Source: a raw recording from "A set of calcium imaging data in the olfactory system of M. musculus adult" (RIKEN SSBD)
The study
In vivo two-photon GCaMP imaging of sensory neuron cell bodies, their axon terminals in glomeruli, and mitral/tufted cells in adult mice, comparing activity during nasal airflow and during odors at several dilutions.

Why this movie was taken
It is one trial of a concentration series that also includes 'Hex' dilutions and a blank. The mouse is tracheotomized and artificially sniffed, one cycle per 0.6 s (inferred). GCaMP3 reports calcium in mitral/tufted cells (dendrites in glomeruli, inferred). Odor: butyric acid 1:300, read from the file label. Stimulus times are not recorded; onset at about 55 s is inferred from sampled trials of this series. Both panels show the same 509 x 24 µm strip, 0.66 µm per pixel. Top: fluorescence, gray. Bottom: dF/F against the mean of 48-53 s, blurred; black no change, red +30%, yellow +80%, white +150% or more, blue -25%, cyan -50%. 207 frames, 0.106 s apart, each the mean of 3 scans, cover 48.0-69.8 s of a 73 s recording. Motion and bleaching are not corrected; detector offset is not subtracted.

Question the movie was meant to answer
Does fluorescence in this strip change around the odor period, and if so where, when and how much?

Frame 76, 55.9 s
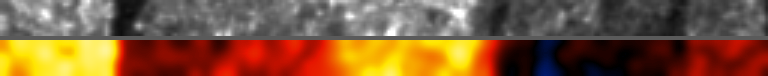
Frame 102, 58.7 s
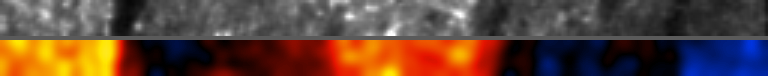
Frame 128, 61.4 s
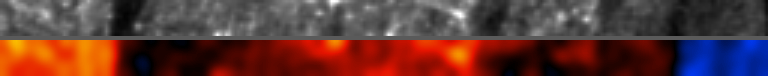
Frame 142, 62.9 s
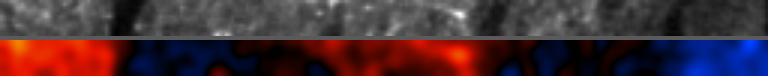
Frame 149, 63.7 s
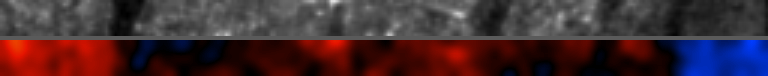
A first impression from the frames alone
One odor turns a glomerulus from strong excitation to lasting silence, and its sniff beat disappears. Seen: mitral/tufted GCaMP3 peaks near +65% at 55.3-55.4 s, is just below rest by 56.3 s, about -14% by 57.2 s and -16 to -17% until the movie ends, with no visible beat while the other territories keep beating. The notes measured the beat falling from about 6% to 0.2%; 'Hex' trials leave it intact. Known: interneurons can silence mitral/tufted dendrites, and suppressed mitral/tufted calcium usually accompanies less glutamate input. Inference: besides inhibition, strongly stimulated sensory neurons may have entered depolarization block, which would remove odor-driven and airflow-driven spikes together and could outlast the odor. The movie cannot separate these.

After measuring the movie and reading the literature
One odor silenced a glomerulus and its beat
In one trial, butyric acid excited one odor-processing unit of a mouse's brain for about a second, then left it dimmer than at rest and with no measurable breathing-linked rhythm for at least 12 seconds, while five neighboring areas kept a rhythm but with altered timing.

What decides the cause could not be tested: there is no recording of sensory axons or glutamate, no receptor blocker and no second butyric acid trial. What is seen is one glomerulus in one trial.

Mitral/tufted cells follow nasal airflow, so every territory in this strip beats once per 0.6 s. In the butyric acid trial the right-end glomerulus (1 of 6 territories) rises first, peaks near +62% at 55.4 s, is back at rest by 56.3 s and stays near -16%, below its resting troughs, to the end of the excerpt. Its beat falls from 6.3% to 0.19%, the noise level, at any nearby frequency; its two halves fluctuate together before (r = 0.96) and not after (0.004). Border, texture, gray level and pixel checks exclude the obvious artefacts. Averaging three scans acts equally before and after, so it cannot have erased the beat.

The switch is absent in 4 of 4 other movies. Hex makes this glomerulus beat more strongly, but afterwards it undershoots and keeps 0.55-0.71 of its beat in 3 of 3 trials; the blank does not.

The neighbors are not unaffected. All five keep a beat, but its timing jumps at odor onset by unequal amounts and stays changed to 68 s; correlation of M with MR1 goes from 0.68 to -0.48, while in the blank it holds. So something changed airflow-driven activity across the strip, or odor lingered. That the silence outlasts the odor is therefore inferred.

Loss of sensory drive is favored at about 55%, depolarization block in particular about 30%. The earliest-responding glomerulus collapses while odor is apparently on, at a rate compatible with drive stopping, and published imaging ties suppressed mitral/tufted calcium to reduced glutamate. Several measurements oppose block: harder-driven L and M recover their full beat, and across 16 excited territory-trials drive does not predict later beat loss (Spearman 0.35, p = 0.19). Wild-type nerves kept firing in the study that showed such silencing without OMP.

Inhibition, about 30%, can do much of this: MR1 and MR2 dim and lose most of their beat in 3 of 3 Hex trials without prior excitation. Their beat is about half restored by 62 s, unlike here. A preprint explains declining responses at high concentration by inhibition.

The nearest opened paper, PMC8059884, already shows adapting and biphasic glomeruli. What remains is a complete loss of the airflow beat for at least 12 s in one glomerulus. The source paper was unreadable and three older relevant papers were closed, so novelty is weakly tested.

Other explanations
1. Inhibition of mitral/tufted dendrites or of sensory terminals, about 30%. For: MR1 and MR2 dim and drop to 0.06-0.25 of their beat in 3 of 3 Hex trials without prior excitation, and keep a dose-ordered deficit after odor (0.54-0.87), just like the right glomerulus. So neither beat loss nor the Hex after-effect identifies block. Against: in all 6 of those cases beat returns to 0.43-0.61 of rest by 62 s, unlike here.
2. Lingering odor, or a changed nasal flow, keeps whichever mechanism is active going. Plausible, not exclusive of the above: five territories keep altered beat timing to 68 s. 'Outlasts the odor' is then unproven. A change in airflow alone does not explain a strong burst and silence in only one territory.
3. Mitral/tufted cells themselves blocked: about 7%; calcium would be expected to stay high, it falls below rest.
4. Receptor antagonism alone: unlikely, as the first response is strong excitation; a later switch is not excluded.
5. Processing or imaging artefact: under 3%.

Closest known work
Nearest opened: PMC8059884 (passages read). Same: in strongly responsive glomeruli, mouse glutamate input turns from sniff-locked to strongly adapting at higher concentration; biphasic excitation-suppression in 26 of 748 pairs; suppressed mitral/tufted calcium nearly always with reduced glutamate. Left as new: complete loss of the airflow beat for at least 12 s, in one glomerulus in one trial.
PMC7198493 (passages read): depolarization-induced silencing of mouse olfactory neurons, rescued by hyperpolarization; drastic in OMP knockouts, while wild-type nerves raised firing, which counts against easy block unless this reporter line lacks OMP (unknown).
PMC11908152 (passages read): mitral/tufted glomeruli rise then fall with concentration, explained by inhibition; says the decrease is not rapid adaptation. Supports rival 1.
PMC7335155 antagonism in sensory neurons and PMC7378796 sniff-locking without odor: passages read, no such switch seen in them.
PMC4672005 (passages read): cites strong peripheral adaptation at high concentration.
Not open: PMC6666444, Lecoq 2009, peripheral adaptation at high concentration, perhaps the closest precedent; PMC3761593, Patterson 2013, odor afterimage; PMC2269541, frog receptor-cell adaptation.

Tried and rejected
Shift or focus, detector floor, saturation, duplicates: rejected. Hidden beat: excluded down to roughly 0.2-0.3%, also at shifted frequency.
Averaging and excerpting: each frame averages 3 scans over 0.106 s against a 0.6 s beat and the color panel is blurred by 4 um; both act equally before and after odor and left 6.26% visible before, so they cannot remove it. The excerpt stops at 69.8 of 73 s, so duration is a lower bound. A dropped or repeated block of frames would shift all territories' phase equally; the shifts differ, so it cannot be the whole cause, though a timing reset of the sniff device on top is not excluded. A narrow strip shows one optical plane of each territory; other parts of the glomerulus are unseen.
Withdrawn from my first version: 'neighbors keep beating normally'; 'two other glomeruli show a milder version' (now at most 1 of 2, ambiguous); Hex after-effect as a step toward block (not specific, and dose is confounded with trial order 18, 20, 21 if file numbers follow time); decay always faster than after Hex (window-dependent: 0.56 s in one fit).
Scripts failed in checks (second part) and were replaced.

